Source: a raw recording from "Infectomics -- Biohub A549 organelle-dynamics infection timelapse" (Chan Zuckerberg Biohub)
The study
Live A549 human lung adenocarcinoma cells carrying fluorescent reporters were filmed on Mantis, a combined label-free and light-sheet microscope, in three conditions: uninfected, dengue virus (MOI 5) and Zika virus (MOI 5), with 81 fields per condition. The collection pairs label-free and fluorescence images of organelle dynamics during infection.

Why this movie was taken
It is one field of the uninfected control, well B2 (no virus or vehicle added), for comparison with the infected wells. It was not chosen for what it shows and may be uneventful. Left: fluorescence, green = CAAX-mScarlet (plasma membrane), magenta = H2B-IFP (nucleus). Right: label-free phase of the same field, one plane. No channel reports infection. 11 frames, 120 min apart, from 5 h to 25 h after the other wells were infected (taking the archive's 'hours post perturbation' as the first frame); 0.260 µm per pixel. Fluorescence is a projection that may not span the cells' whole depth, shown at gamma 0.7 with fixed contrast; the brightest parts can saturate. Bleaching, drift and focus are uncorrected. Fields of one well can overlap, so they are not independent replicates.

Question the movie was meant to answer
How do the shape, position, number, membrane and nuclei of uninfected A549 cells behave over these 20 h, as a baseline for the infected wells?

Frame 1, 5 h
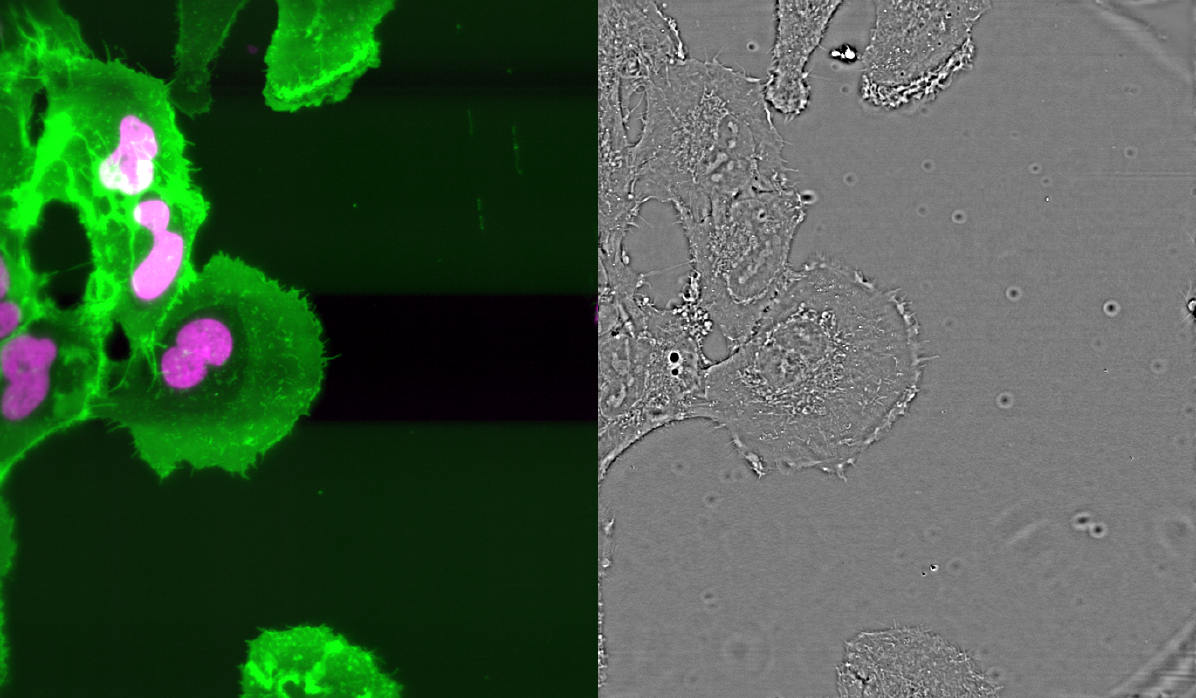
These are A549 cells, a migratory lung adenocarcinoma line that grows as loose epithelial islands. CAAX-mScarlet, anchored by its lipid tail mainly to the inner face of the plasma membrane, outlines edges, folds and contacts; H2B-IFP, built into chromatin, reports nuclear shape and would reveal mitosis. Normally, actin polymerisation pushes the free edges out while adhesions and myosin contraction hold and retract the rest, and cells divide roughly once a day. This well received no virus, so the series asks how much movement, reshaping and division happens without infection.

At 5 h the cells are attached, spread and in interphase: no nucleus in view shows condensed chromosomes. The cell at the island's border is flattened toward open substrate in a broad, fan-shaped lamella fringed with short spikes, and its granular organelles gather around the nucleus in phase. That shape suggests protrusion, but one frame cannot show movement. Its neighbours are joined by membrane-rich contacts and thin processes around cell-free gaps; the strongest CAAX signal there probably marks folded or overlapping membrane. A separate cell carries a thick, ruffled margin. Several nuclei are lobed or pinched, so lobulation already exists without virus, although touching paired nuclei in binucleate cells could look similar.

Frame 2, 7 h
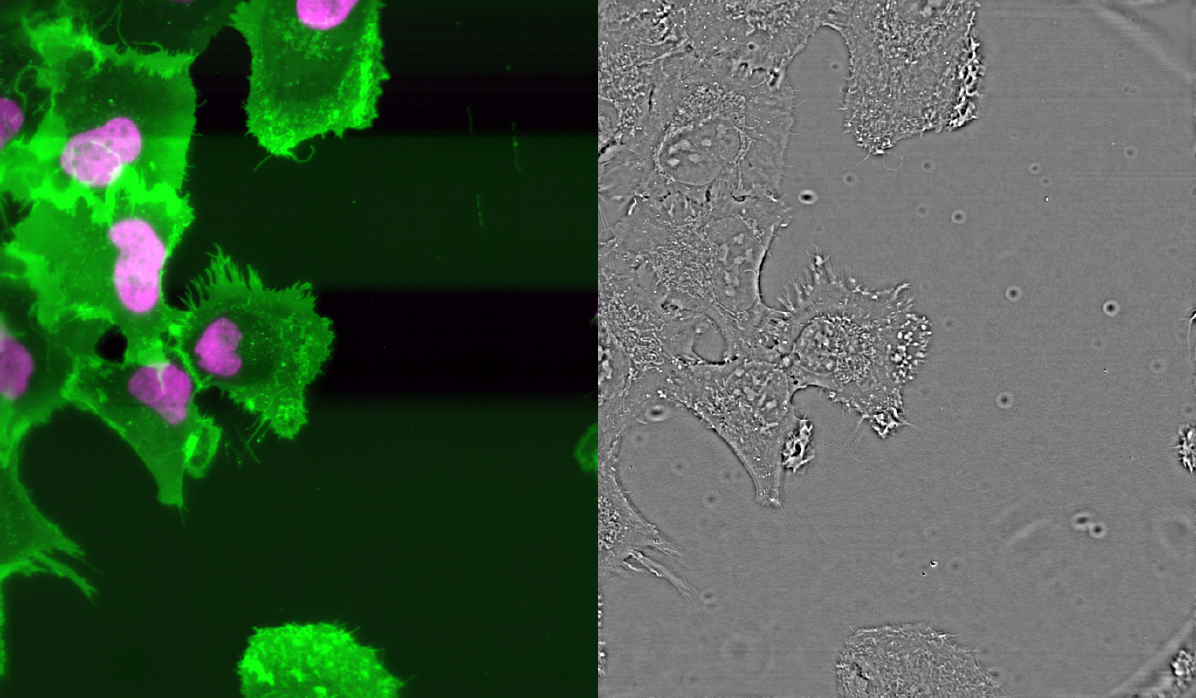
The island is actively remodelling without virus, and its border has probably gained a cell by division. Where one broad fan with a large bilobed nucleus sat at 5 h, two smaller cells now adjoin, each with a smaller interphase nucleus. These nuclei flank the old nucleus's position and hold about 44% and 52% of its H2B signal, as expected of sisters sharing one replicated chromosome set. Mitosis and respreading could fit within two hours, but no condensed chromosomes were caught, so a neighbour moving in while the fan shrank is not fully excluded.

The outer cell's upper margin has pulled back, leaving comb-like spikes reaching roughly to its former edge; these are probably retraction fibres still attached to the substrate. Its outward edge and the adjoining cell's side carry ruffles, suggesting continued actin-driven protrusion. Behind them, flat membrane has closed the larger cell-free gap, while the small one persists. The sharply pinched nucleus has become a thicker bean shape, so some lobulation is reversible, probably as mechanical confinement eases. The formerly separate upper cell has advanced into view, and its ruffled margin now faces sideways.

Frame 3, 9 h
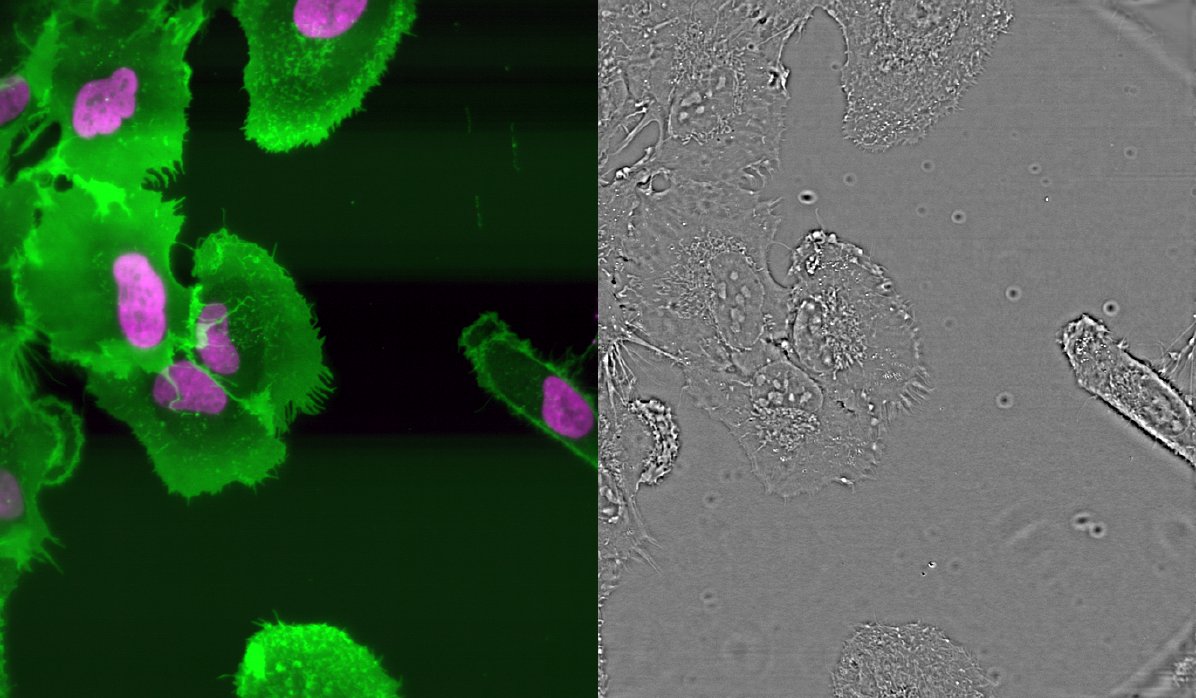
The two border cells are spreading away from each other, consistent with contact biasing protrusion toward open substrate. They now share a narrow, membrane-rich seam with both nuclei beside it, while their broad lamellae face outward. The outer cell has refilled the spiky upper margin left by retraction and now carries spikes lower down; the inner cell's tapered tail has become a wide fan. In other cells, local Rac-driven actin assembly and myosin contraction can switch edges this way. Their similar, relatively dim H2B signals still fit sister cells but do not prove division.

The island also loosens: the earlier small hole is no longer an enclosed space, while new gaps open between cells farther in and toward the upper side. The large nucleus has lost much of its side notch, while the outer cell's has become bent, so nuclear shape is changing both ways. The upper cell's ruffled side has flattened and advanced, and an elongated, ruffle-tipped cell has entered. No condensed chromosomes are visible.

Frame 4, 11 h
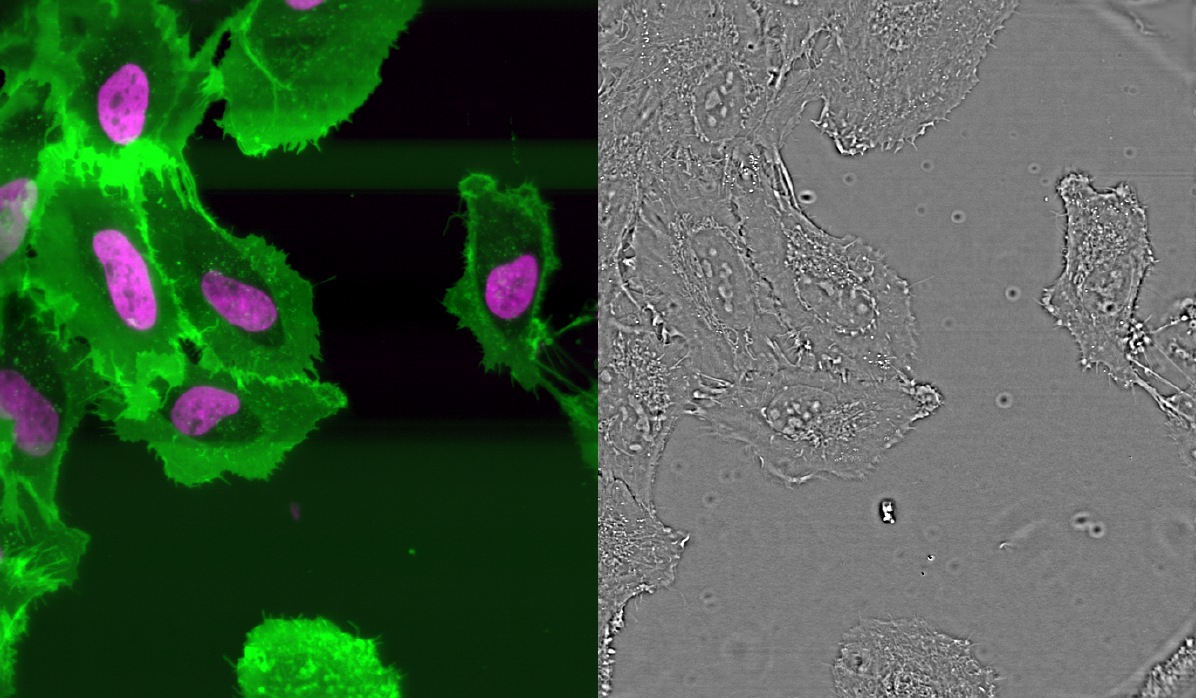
The loosening seen at 9 h has reversed: the border cells are knitting back into the island while still dispersing from each other. The outer cell has extended along the large cell's flank to meet the upper neighbour, closing the inlet between them. A spiky, CAAX-rich band now joins all three, probably overlapping lamellae and folded membrane, though CAAX alone cannot show mature junctions. The fan-shaped upper cell has also gained a contact.

The two possible sisters' nuclei lie about twice as far apart, with a longer seam between the cells; the lower cell has stretched along it into a ruffled tip. The outer cell's bent nucleus and the upper neighbour's lobed one are now smoother ovals, further evidence that lobulation is reversible.

The elongated cell has moved farthest, its nucleus advancing about two nuclear lengths. It is now shorter and broader, with several ruffled corners and thin processes linking it to a cell behind. The isolated lower cell has barely moved, so motility varies widely even without virus. No mitosis is visible.

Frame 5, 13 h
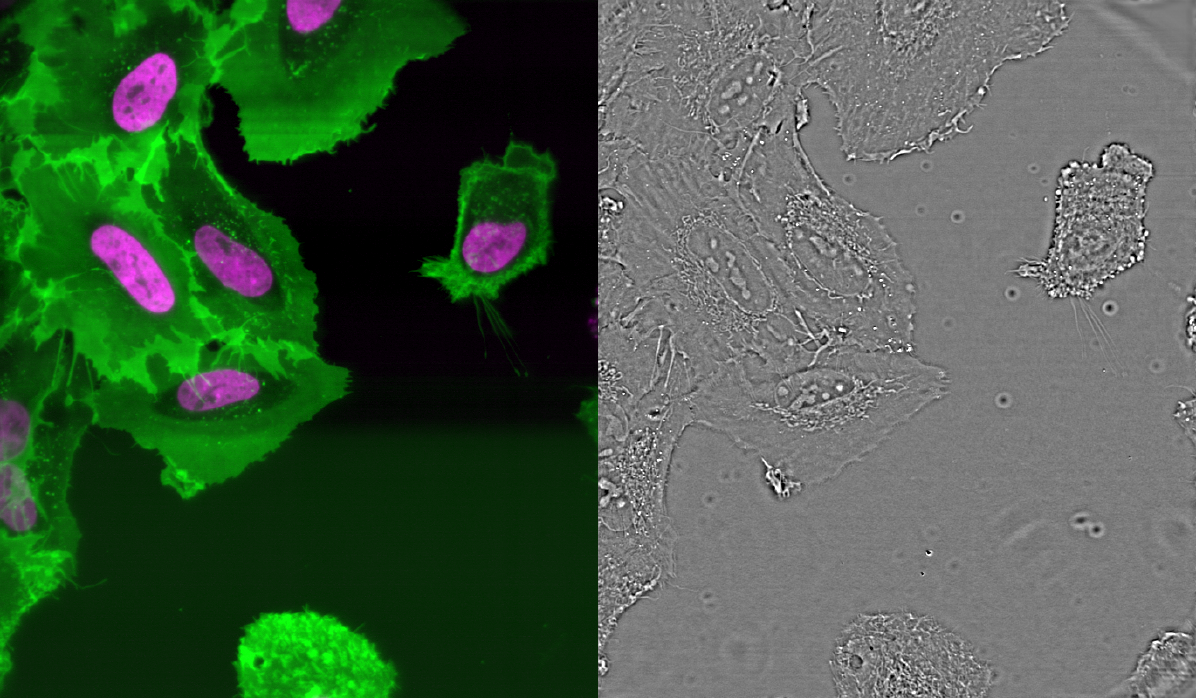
The elongated cell has broken its links to the cell behind and now migrates alone. Its rear has drawn in, leaving long, thin fibres pointing back toward the former contact, while its nucleus has advanced less than one nuclear length. Myosin contraction probably pulled the tail free faster than adhesions could all release, leaving retraction fibres. A small ruffle at the opposite end may mark the new front, and the nucleus has gained a notch.

The island instead consolidates. The dense CAAX band has opened into broad, jagged sheets, and fine membrane fingers cross the lower cell's nucleus in projection, suggesting neighbours overlap. That cell's ruffled tip has flattened into a lamella and its nucleus has become a smooth oval. The fan-shaped cell keeps advancing outward.

At the island's inner edge, two dim, rounded nuclear profiles replace one large profile; division, a lobed nucleus or cell exchange could explain this. No condensed chromosomes are visible.

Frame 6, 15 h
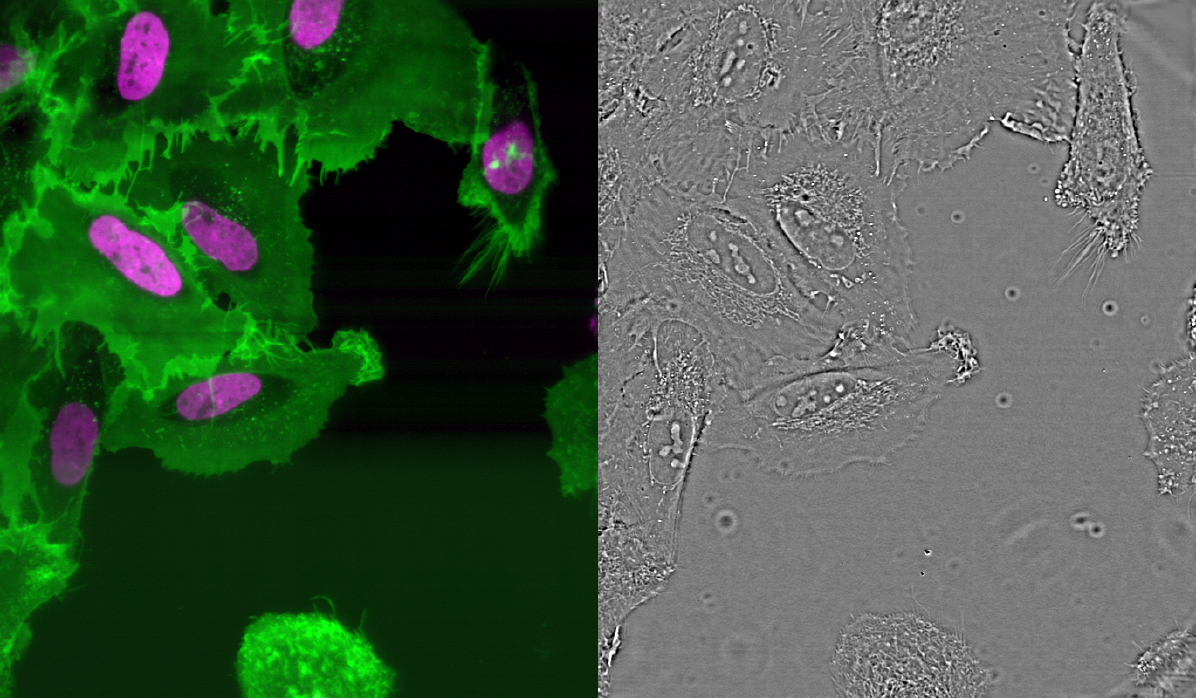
The island is closing its outer gap as cells from separate directions meet. The fan-shaped upper cell has spread onto the outer border cell, whose upper edge has also advanced, so the dark inlet between them is now a seam. Its comb of CAAX-rich fingers suggests that lamellae overlap there rather than stop at first contact.

The lone cell has advanced about 23 µm, a little over one nuclear length, and now touches the fan's margin. This confirms that the small ruffle at 13 h marked its front. It has stretched into a narrow wedge, shedding a fresh brush of retraction fibres behind, as expected when the rear contracts faster than its adhesions release.

The lower cell has moved its ruffling from its lower edge, now a smooth lamella, to its outward tip, probably as local actin assembly shifted.

Where two dim nuclear profiles lay at the inner edge, only one smooth oval is visible, which weakens division there; lobe smoothing or cell exchange remains possible. No mitosis is visible.

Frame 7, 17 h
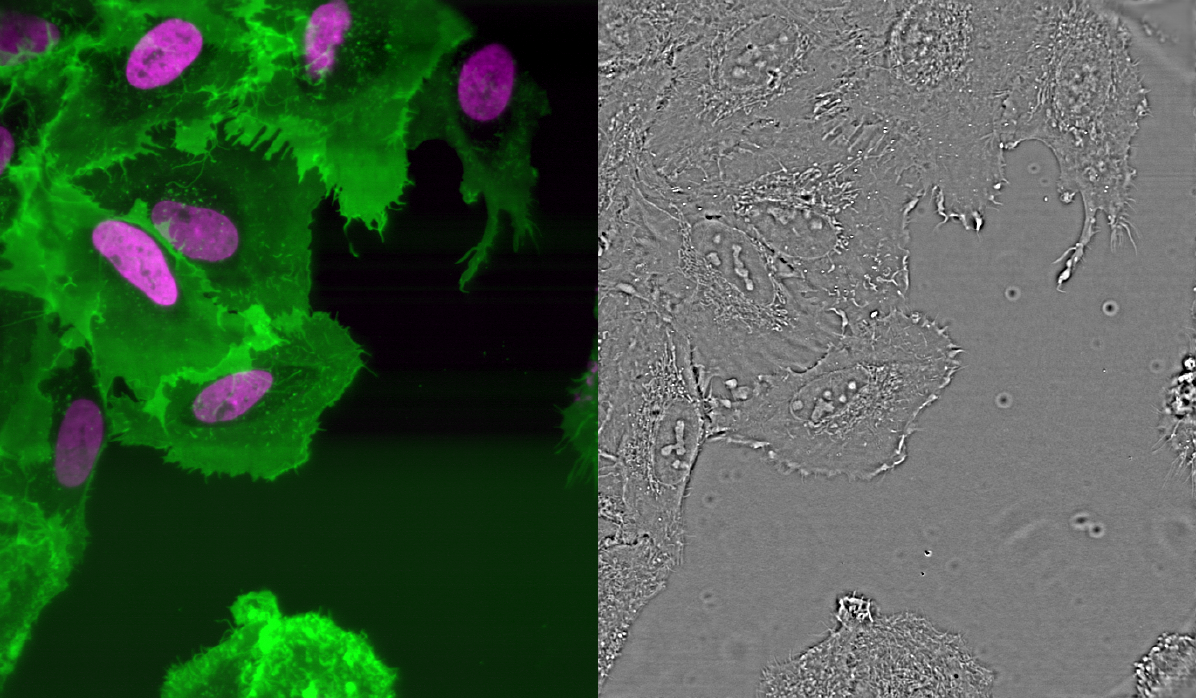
The island is taking in the lone migrant, which has switched from travelling to spreading. Its nucleus has advanced about one more nuclear length, while its narrow wedge has flattened into a broad sheet against the fan-shaped cell. Its CAAX signal is dimmer, as expected when folded membrane is spread thin. Its rear is still held by a forked tail, so adhesions there have probably not all released.

The fan-shaped cell has pushed a broad tongue of lamella into the open gap, trailing thin fibres at its tip. The lower cell's ruffled knob has become a wide, spiky lamella that meets the outer cell's side. Local adhesion probably turned upward-folding ruffles into flat, attached membrane. The outer cell's nucleus has shifted inward and rounded; the larger cell's membrane now crosses its end, consistent with overlap.

The previously quiet isolated cell has probably gained a neighbour: a sheet with dimmer CAAX now presses against its side, a membrane-rich line separates the two, and a ruffle rises at their junction, facing the island. The original cell's own outline has hardly changed. Another cell at the field's margin has pulled back. No mitosis is visible.

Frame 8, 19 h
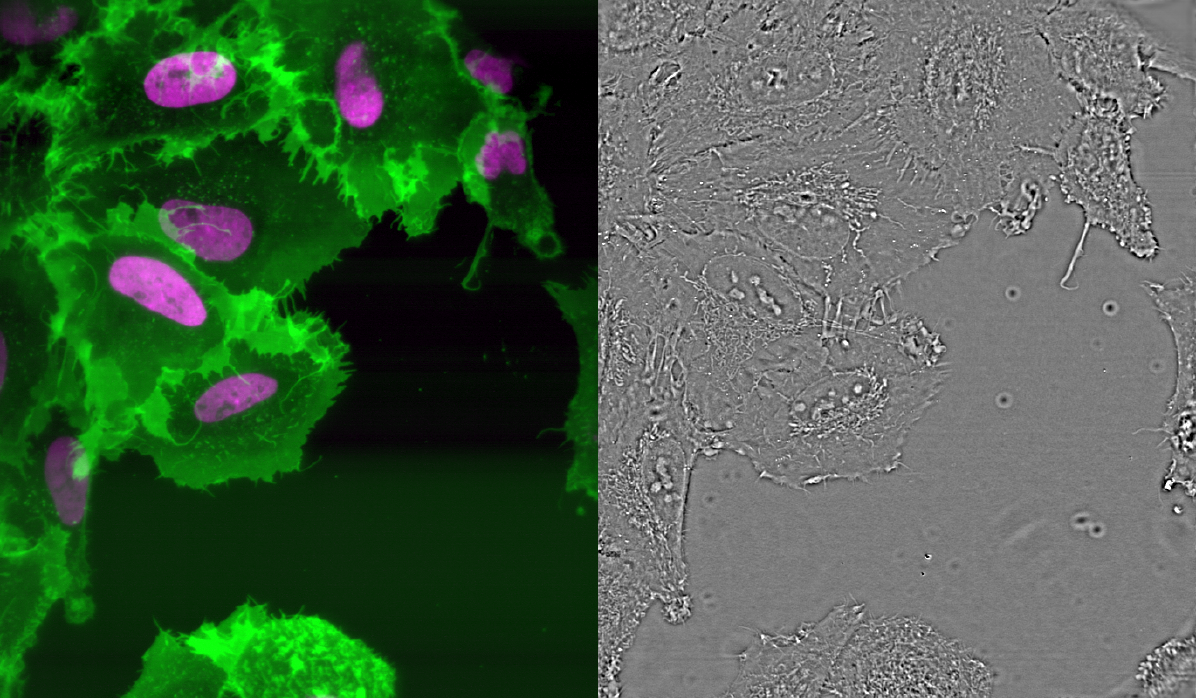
The former migrant has probably divided, adding to the evidence for proliferation at 7 h. Its single large oval nucleus at 17 h is replaced by two smaller, irregular nuclei in two compact cells joined at a narrow waist, as expected soon after nuclear envelopes re-form. Together they hold about nine-tenths of its H2B signal, though unequally, perhaps partly because detection fades toward the field's corner. One long tail fibre still ends at the same spot, suggesting that substrate anchors survived rounding. Mitosis itself fell between frames, so a newly arrived cell is not fully excluded.

Elsewhere the island keeps trading edges. The outer cell's lamella has advanced into the gap, while the fan-shaped cell's smooth tongue has folded into CAAX-rich ruffles. The lower cell's lamella has ruffled again, with fibres spanning a new notch beside the outer cell, probably marking partial loss of overlap. Farther in, the larger cell's membrane fingers now extend over more of the outer cell's nucleus, strengthening the overlap reading. The isolated cell keeps its outline, while the cell beside it spreads; the ruffle at their junction has flattened into a lamella, with a membrane-rich band along the contact.

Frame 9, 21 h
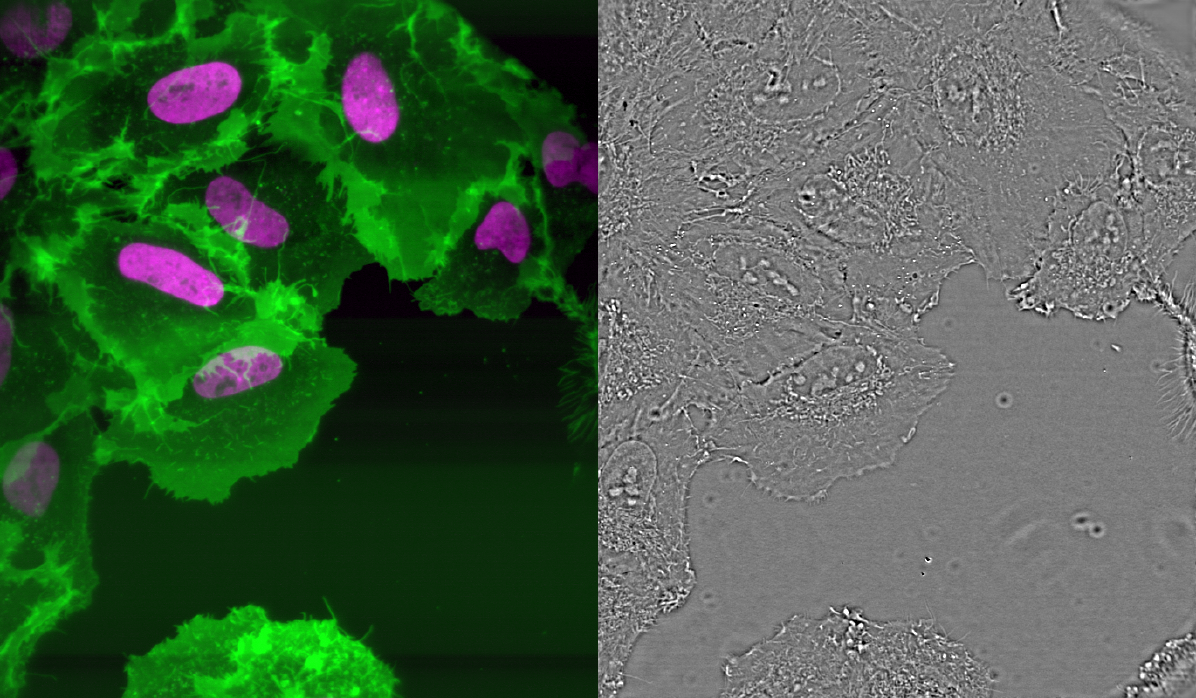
The former migrant's probable daughters look to be re-entering interphase and rejoining the island, which strengthens the division reading. The irregular nucleus of one at 19 h is now larger and smoother, though still indented, as chromatin decondenses and the cell flattens; a broad, ruffle-edged lamella replaces its compact body, and the long tail fibre is gone. The other is probably the nucleus now farther outward, but a second nuclear profile overlaps it there, so its identity is less certain.

The fan-shaped cell has flattened its ruffles back into a smooth tongue that meets this daughter and covers the outer cell's upper corner. The outer cell is still advancing lower down: part of its exposed front has moved roughly 10 µm into the gap, and its nucleus, now narrower, has shifted about 10 µm outward as well. A jagged CAAX-rich sheet with branching fingers now covers about a third of the lower cell's nucleus, so overlap is spreading there, while that cell's outward margin has smoothed into lamella.

The tapered cell at the lower flank has widened as its nucleus rounded. At the opposite margin, a cell has retracted, leaving a dense brush of fibres. No condensed chromosomes are visible.

